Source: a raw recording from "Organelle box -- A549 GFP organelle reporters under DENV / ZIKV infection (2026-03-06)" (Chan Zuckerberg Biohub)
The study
Live A549 human lung adenocarcinoma cells, each well carrying one GFP-tagged organelle marker, were imaged in 3D every 6 hours on a spinning-disk confocal under four conditions: two uninfected replicate wells, Dengue virus and Zika virus. The collection lets organelle reporters be compared with and without infection.

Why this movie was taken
It is one field of uninfected control well B3, one of 17 uninfected fields with this marker (wells A3 and B3); 9 Dengue and 9 Zika fields share its layout and fixed contrast. Left: GFP-tagged VPS35, a marker for retromer/endosomes, as the archive's maximum projection, which may not span the cells' whole depth. Right: label-free phase, one plane, reconstructed from brightfield. Both panels are grey and show the same field; 0.353 µm per pixel. There are only 4 frames, at 0, 6, 12 and 18 h after the first; in infected wells filming began a few hours after virus was added, dose not given. Cells can move, divide or detach unseen between frames. Fluorescence is reduced in size, shown with gamma 0.7, and can saturate. Bleaching, drift and focus are uncorrected. Nobody chose the field for what it shows; it may be uneventful.

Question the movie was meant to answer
Without virus, how do the VPS35-GFP signal and the cells' number, shape and position compare across the four time points, as a baseline for the infected wells?

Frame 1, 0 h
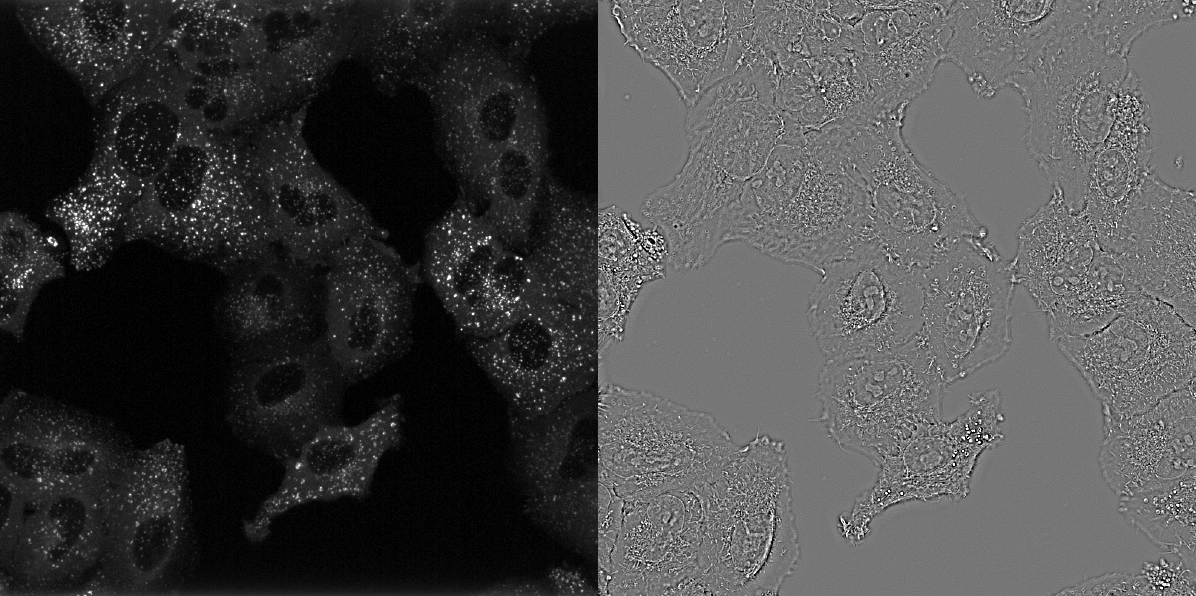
These A549 lung adenocarcinoma cells are sorting cargo through endosomes, and VPS35-GFP reports where retromer sits. VPS35 is the scaffold of the VPS26-VPS29-VPS35 trimer. In other work, Rab7 and SNX3 recruit it from the cytosol to endosomal membranes, where it helps return receptors and transporters to the Golgi or plasma membrane, sparing them from lysosomes. Dengue and Zika viruses enter through endosomes, so these uninfected cells set the baseline for retromer distribution, growth and movement.

At 0 h both retromer pools are visible: discrete puncta, probably retromer-coated endosomes, over a diffuse cytosolic haze that is largely excluded from nuclei. Puncta that overlie the dark nuclei most likely lie above or below them, flattened together by the projection. Some cells hold dense, bright puncta, packed beside the nuclei or toward one end, while neighbours are dim with few; this probably reflects unequal reporter expression as well as endosome number, depth or state.

The cells form spread, adherent islands with broad cell-free gaps, leaving room to migrate and divide. One cell at an island's lower edge extends a narrow process into open space, suggesting polarised migration, though a single frame cannot show direction. Phase shows mostly flat, intact cells and no clear mitotic figure.

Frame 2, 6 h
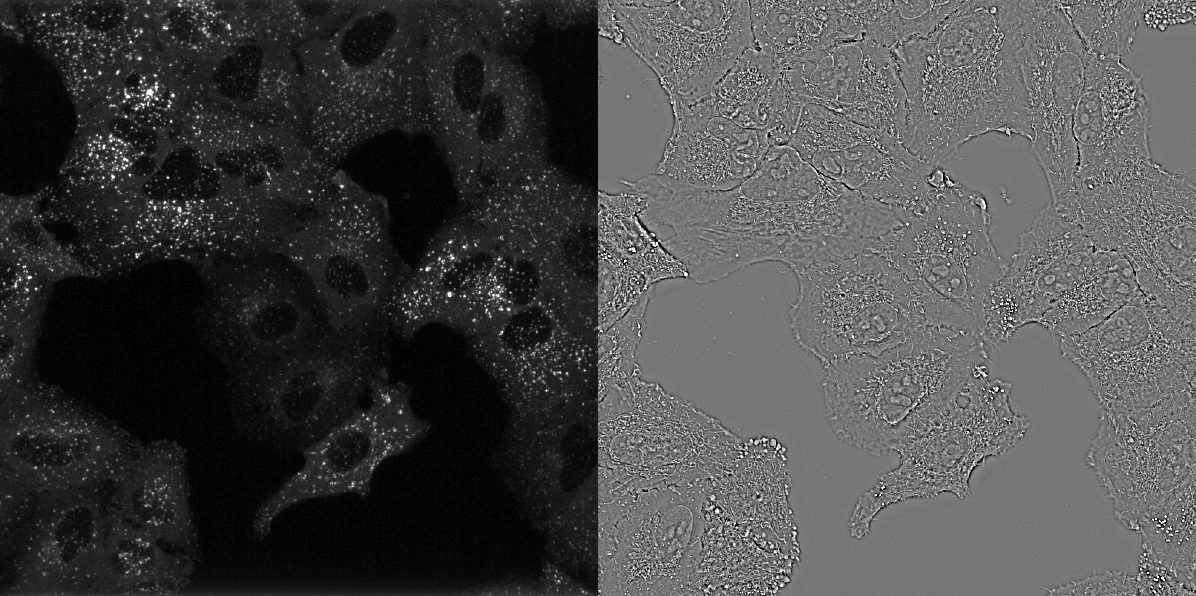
Two cells have probably divided since 0 h while the sheet keeps spreading. In the upper island, the cell with a very large nucleus (about 20 by 26 µm) and bright puncta filling its outer end has been replaced by two cells. Their curved nuclei face each other across a seam, and each holds a tight VPS35-GFP cluster on the side away from it. Daughters would inherit the mother's retromer-coated endosomes, and dynein probably gathers them toward each microtubule-organising centre. In the lower-left island, a one-nucleus margin cell with peripheral puncta has likewise given way to two compact cells with clusters beside or over small nuclei. Their beaded free edge fits blebbing as daughters re-spread, though stress or retraction could also bead a margin. Neighbours exchanging places remains possible, since no mitotic figure was caught.

A large cell beside the first pair now spans to its left neighbour behind a smooth, thin edge, probably by protrusion. The bridge between the central and right-hand islands has broadened, and cell-free area falls from about 35% to 26% of the field. Puncta and haze persist with no field-wide shift.

The lone cell's narrow process has drawn in only slightly while its broad edge advanced about 10 µm, so I now read the process as more likely a trailing tail than a leading protrusion.

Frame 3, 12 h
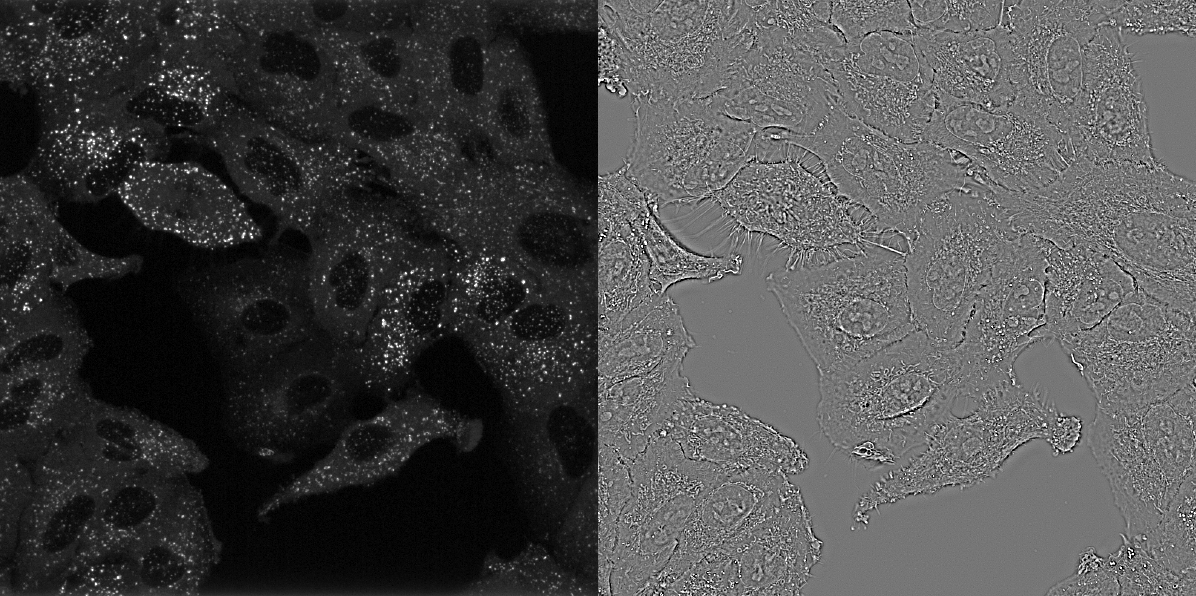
The large cell that spanned the upper gap at 6 h has probably entered mitosis. A compact cell now occupies its place, tethered by radial fibres that look like retraction fibres. Its nuclear shadow is almost gone: VPS35-GFP haze fills the centre around faint dark patches, as expected if the nuclear envelope has broken down and admitted cytosolic retromer. Phase shows short rods there instead of a nuclear outline and nucleoli, probably condensed chromosomes. Its bright puncta, if this is the same cell, have left their cluster beside the nucleus and spread widely, most densely within about 6 µm of the edge and sparsely over the centre. Simple contraction could also produce the fibres, but would not explain the lost nuclear shadow or the rods.

Its contraction reopens space it had covered, while the upper-right gap has filled as neighbouring islands merged; cell-free area still falls, from about 26% to 19%. The upper daughter pair has moved apart, each with its cluster still beside its nucleus. In the right-hand island, two adjoining nuclei with bright puncta have separated, with a clear seam between them.

The lone cell pushes a broad lobe about 19 µm forward as its thin tail follows by only about 5 µm, supporting migration away from the tail. The lower-left pair's margin has lost most of its beading and advanced, so any blebbing or retraction was reversible. Elsewhere, puncta and haze persist.

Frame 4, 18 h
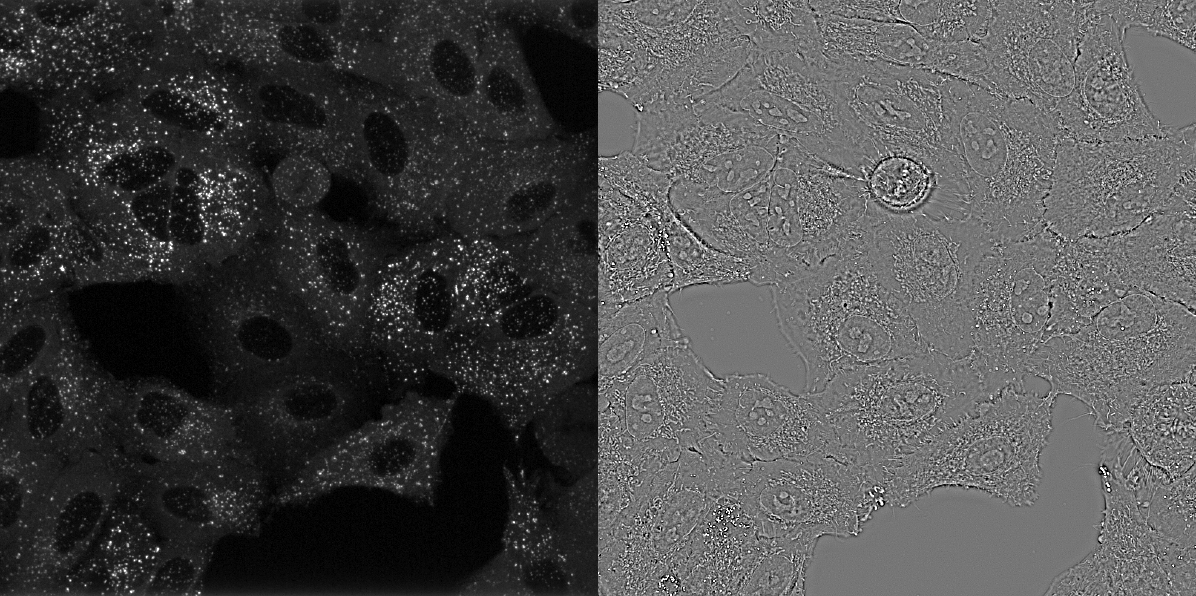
The cell I read as mitotic at 12 h has most likely divided. A pair of flattened cells now sits beside its former position, their nuclei facing across a narrow seam and again excluding VPS35-GFP haze. Both carry bright puncta, mostly away from the seam, so daughters would have inherited retromer-coated endosomes from the parent and re-gathered them near their nuclei. A neighbour moving in remains possible, as division itself fell between frames.

Two more cells now look mitotic. Near the pair, one has rounded up to about 20 µm across on thin fibres, its haze filling the interior without a clear nuclear shadow: probably a mitosis, though detachment or death is possible. Its few puncta may partly lie outside the projected depth. At the right-hand margin, a large dim cell that had a clear nucleus at 12 h has pulled in on fibres. Phase shows rods inside it, and its haze drops by about half in a band roughly 4 µm wide with haze on both sides, most simply chromosomes aligned on a metaphase plate.

The lower-left and central islands have joined, enclosing one remaining gap while another stays open; cell-free area is down to about 13%. The tailed cell withdrew its lobe and broadened as it touched the lower-left island behind and a right-hand neighbour in front, yet its nucleus moved on another 10 µm or so, so its front changed shape without stopping the cell body.

Puncta and haze persist without a field-wide shift, so this baseline includes division, crowding and strong cell-to-cell variation.

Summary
Retromer cycles between the cytosol and endosomes; in other work, its VPS35-VPS26-VPS29 trimer helps recycle membrane proteins that would otherwise reach lysosomes. Here VPS35-GFP stays in both pools for 18 h, as puncta over a cytosolic haze excluded from interphase nuclei. At 0 h, spread A549 cells form islands with broad gaps, and puncta differ strongly between neighbours. By 6 h, two cells have probably divided: each gives way to a close pair with VPS35-GFP clusters beside or over the nuclei, and one pair has a beaded margin. At 12 h, a neighbouring cell has contracted onto retraction fibres with its nuclear shadow almost lost, rods inside and its puncta dispersed, so it has probably entered mitosis. Two facing nuclei lie there at 18 h, consistent with daughters. By then a second cell has rounded nearby and a third, at the right-hand margin, shows a probable metaphase plate. Islands merge by 18 h; the tailed cell withdraws the lobe it extended at 12 h and broadens, while its nucleus keeps moving. Movement, re-spreading and probably division make the sheet more continuous.

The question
Largely, for this one field. VPS35-GFP keeps its puncta-plus-haze pattern: within cells, punctate area stays at 6.2–6.7% and median haze changes by about a tenth at most, a small early rise near the display's grey-level step. Brightness and clustering vary between cells. Gamma, possible saturation, uncorrected bleaching and limited projection depth prevent any finer intensity comparison. Visible nuclei and mitotic cells rise from about 23 at 0 h to 27, 30 and 34, give or take two or three at edges and in lobed nuclei; division and entry from outside cannot be fully separated. Cell-free area falls steadily, about 35, 26, 19 and 13% of the field, and falls similarly in one other field of this well (36 to 20%) and one of the replicate well (33 to 10%). Most cells stay flat and intact; shape changes most in the probable mitotic cells (12, 18 h), the new pairs and the tailed cell, whose nucleus moves roughly 7–10 µm per 6 h. This field alone cannot show variation between wells, or any virus effect.

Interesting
1. Retromer-coated endosomes may disperse at mitosis and regroup afterwards: puncta are scattered and edge-rich at 12 h, then lie beside the paired nuclei, away from their seam, at 18 h. The upper pair at 6 h shows the same mirrored clusters. In other cells, RAB5 endosomes cluster at spindle poles before envelope breakdown, then disperse into the spindle region (PMC6163544); here few puncta lie over the centre. Confidence is moderate for division, low for regrouping. Image every few minutes with DNA and microtubule dyes.

2. Bright clustered puncta recur in the right-hand island at every time point, beside dimmer cells. They stay with the same two neighbouring nuclei, which separate with a clear seam by 12 h. This could mean a lasting, perhaps inherited, difference in reporter expression or endosome state. The variation is clear; persistence within one cell is moderately sure. Track cells, then stain for total VPS35, VPS26 and Rab7; a knock-in tag would test the expression explanation.

3. The tailed cell lost its forward lobe between 12 and 18 h as it touched the lower-left island behind and a right-hand neighbour in front, yet its nucleus kept going the same general way. Contact may have reshaped its front, or the lobe may have retracted independently. The shape change is clear; the cause is a guess. Film contacts rapidly with a Rac or actin reporter, and compare isolated cells and E-cadherin-depleted cells.

